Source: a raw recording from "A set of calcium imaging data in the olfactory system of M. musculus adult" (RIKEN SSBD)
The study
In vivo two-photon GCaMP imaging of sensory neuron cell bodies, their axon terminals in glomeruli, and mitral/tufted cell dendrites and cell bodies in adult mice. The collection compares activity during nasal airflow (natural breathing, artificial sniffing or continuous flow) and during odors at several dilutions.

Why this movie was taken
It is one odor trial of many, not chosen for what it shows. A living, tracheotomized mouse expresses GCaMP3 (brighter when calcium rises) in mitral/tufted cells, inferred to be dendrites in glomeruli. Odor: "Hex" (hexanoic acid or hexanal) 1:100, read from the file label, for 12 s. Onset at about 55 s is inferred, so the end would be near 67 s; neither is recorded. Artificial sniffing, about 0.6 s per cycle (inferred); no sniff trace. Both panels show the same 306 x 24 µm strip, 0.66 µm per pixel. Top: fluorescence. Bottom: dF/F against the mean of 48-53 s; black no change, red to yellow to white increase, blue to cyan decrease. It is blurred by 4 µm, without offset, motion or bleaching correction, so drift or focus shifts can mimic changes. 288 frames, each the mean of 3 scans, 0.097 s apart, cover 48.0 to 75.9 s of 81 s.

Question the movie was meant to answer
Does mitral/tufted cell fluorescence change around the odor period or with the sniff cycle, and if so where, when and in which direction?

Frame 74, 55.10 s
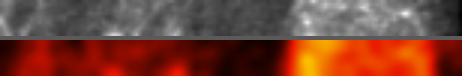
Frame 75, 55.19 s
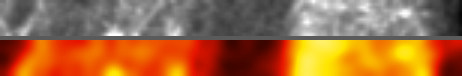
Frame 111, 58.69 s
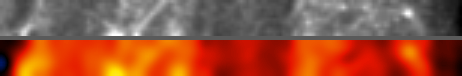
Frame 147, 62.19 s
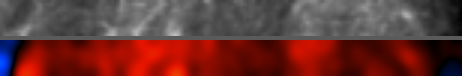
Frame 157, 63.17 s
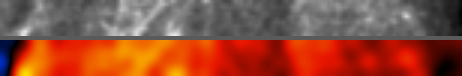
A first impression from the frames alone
The glomerulus that adapts early, not the one with the longer-lasting strong response, undershoots after odor. Frames and traces: the first territory's crests fell from about +90% to +40% within some 4 s. After odor it sat about 6-9% below its pre-odor level until the clip ended. The second territory kept crests of 70-80% longer, then returned near baseline with no sustained deficit. A simple reading, in which more accumulated calcium or firing causes a larger afterdepression, predicts the reverse. Inference: early adaptation and the post-odor deficit may come from one slow process in the first glomerulus, such as receptor adaptation or presynaptic or periglomerular inhibition that builds during odor and outlasts it. A fall below rest also implies that this glomerulus had tonic or airflow-driven calcium to lose, and its airflow ripple shrank too. Two glomeruli cannot establish a rule.

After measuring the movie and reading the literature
Early-adapting glomerulus dims after odor, repeatedly
In one mouse, in 4 of 4 recordings of the same spot, the one of two neighboring odor-input units whose response to a 12-second odor faded sooner stayed about 7-8% dimmer than before the odor, with about a third of its sniff-by-sniff flicker, for the roughly 8 seconds left in each clip; the cause is untested.

The strip shows two territories, probably glomeruli filled by mitral/tufted dendrites, with dimmer tissue between. The first reader said that the right-hand one (G1) adapts early and then sits below rest after odor, while the left-hand one (G2) stays strong longer and simply returns.

First, the limits. The cause cannot be tested here: there is no sensory-input recording, drug, no-odor trial, second animal or further glomerulus. Everything below concerns two territories in four trials.

The observation holds. In the main movie G1's sniff crests fell from +91% to +41% within 3-5 s; the brighter half of G2 fell from 82% to 73%. By 9-12 s the two were close, so the difference is mainly in speed. Half-times were shorter in G1 in 4 of 4 trials, although exponential fits were unstable and do not all agree. After odor G1 was 6.7-8.0% below its late pre-odor level in 4 of 4 trials; G2 was within about 1% of it in three and 3-5% below in _16. The dip follows G1's borders, repeats in shape (r = 0.89-0.94), is not explained by in-plane movement, and shallows before the clip ends.

The most informative addition is the airflow ripple. G1 kept 30-39% of its pre-odor flicker, G2 52-93%, and movement at the strip's left edge 90-101%. So sniffing continued, but G1 responded less. The gray and color panels agree, and averaging, blur or saturation would not create the contrast. Sensor curvature at low calcium could exaggerate it, and axial focus cannot be measured.

Against a G1-only account, the gap also dipped about 3% in three trials and lost about half its ripple in two. Part of the effect may be broader, or blurred or out-of-focus signal.

One slow process behind adaptation and dip is plausible: depth goes with half-time (r = 0.96) and with ripple loss (r = 0.95). But this is mostly one contrast between two territories; trial by trial it holds in G2 and not consistently in G1. I favor sensory-neuron adaptation (about 45%), because habituation after a long odor was placed in the periphery and suppressed output matches reduced glutamate. Adaptation within the bulb is a serious rival. The reader's argument against an activity-dependent after-effect is fair but weak, since the response totals differ little.

The likely source paper could not be read. The nearest paper opened, PMC4585128, reports lasting habituation to later odors; what remains new is the paired dip and airflow-ripple loss in the earlier-adapting glomerulus. It is a well-repeated new case of a known kind of after-effect.

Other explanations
1. Bulbar process, about 33%: presynaptic (GABA-B) or periglomerular inhibition, synaptic depression or neuromodulation outlasting odor. For: bulb-level adaptation in PMC8474650; the gap and G2 share the drop in some trials. Against: G1 still follows odor sniffs, which argues equally against a full sensory shut-off. Not excluded.
2. Intrinsic dendritic after-effect (calcium-activated potassium current, extrusion, buffering), about 12%. For: G1a has the highest early response; within G1, dip goes with early response (r -0.5 to -0.9), though shared background dilution would give that too. Against: G2R has more integrated response (5.8; G1a 5.3; G1 4.3) and no dip in _20. Weak: G2L (4.6) has less than G1a.
3. Residual odor or slow decay masking a G2 dip, about 5%. G2 is flat near zero for about 6 s in _20 and _19.
4. Axial focus change or bleaching as the main cause, about 5%. Against: G1-limited profile, 4 of 4 repeats, small in-plane shift, partial recovery. Axial movement is not measurable here.
5. Display and processing. Averaging 3 scans, the 4 µm blur, the missing offset and clip limits act alike on both territories and change size, not the G1/G2 contrast; gray and color panels agree. The blur mixes G1 into its edges and perhaps the gap. The 5 s baseline matters: in _16 it drifts, and the late baseline shrinks G1's dip from -0.104 to -0.080. The excerpt ends at 75.9 s, so full recovery is unseen.
6. GCaMP3's curved response at low calcium may exaggerate ripple loss, so dip and ripple are not independent evidence.

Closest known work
Nearest opened: PMC4585128: a 30 s odor reduces later glomerular GCaMP2 odor responses for minutes; site inferred peripheral. Same: after-effect of a long odor in a glomerulus. Differs: tests later odor pulses; the passages read report no resting drop or loss of airflow ripple. Left as new: two neighboring glomeruli compared, with the earlier-adapting one alone dipping clearly in every trial and losing most of its airflow ripple.
PMC8474650 (opened): mitral/tufted glomeruli adapt more than sensory input; 438 of 500 two-photon measurements return to baseline, a minority are more complex, including suppression. Differs: repeated pulses; no link between adaptation speed and post-odor deficit in passages read.
PMC8059884 (opened): adapting and suppressive responses, suppression matched by lower glutamate. Differs: during short odor.
PMC13116878 (opened): basal glomerular activity partly driven by airflow, so there is calcium to lose. Differs: no post-odor dip in passages read.
PMC6581506 (opened): fly slow adaptation not explained by GABA-A or GABA-B. Different animal.
PMC6666444 (Lecoq 2009; not readable): known only by citation as peripheral fast adaptation at high concentration.
Also opened, no match in passages read: PMC3610170, PMC11908152, PMC8127944, PMC8369031, PMC3578271.

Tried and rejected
- In-plane drift or bleaching as the whole cause: not supported.
- Weaker sniffing after odor: not supported; left-edge ripple, probably tissue movement, ratio 0.90-1.01.
- Dip scaling with integrated response: wrong direction (r = 0.37 over 16 region-trials, two territories).
- A within-territory adaptation rule: positive in G2, inconsistent in G1.
- Exponential time constants in G1: unstable (1.4-8.5 s; in _16 not shorter than in G2), not used; the speed claim rests on half-times and, in _20 and _17, on 3-5 s crests. In _16 and _19 the 3-5 s crests differ less.
- A strictly G1-only effect: rejected. Gap dips about 3% in 3 of 4 trials and its ripple falls to 0.41 and 0.52 in two; G2 dips 3-5% and its ripple falls to 0.52-0.65 in _16.
- Deeper dip in _16: partly baseline drift.

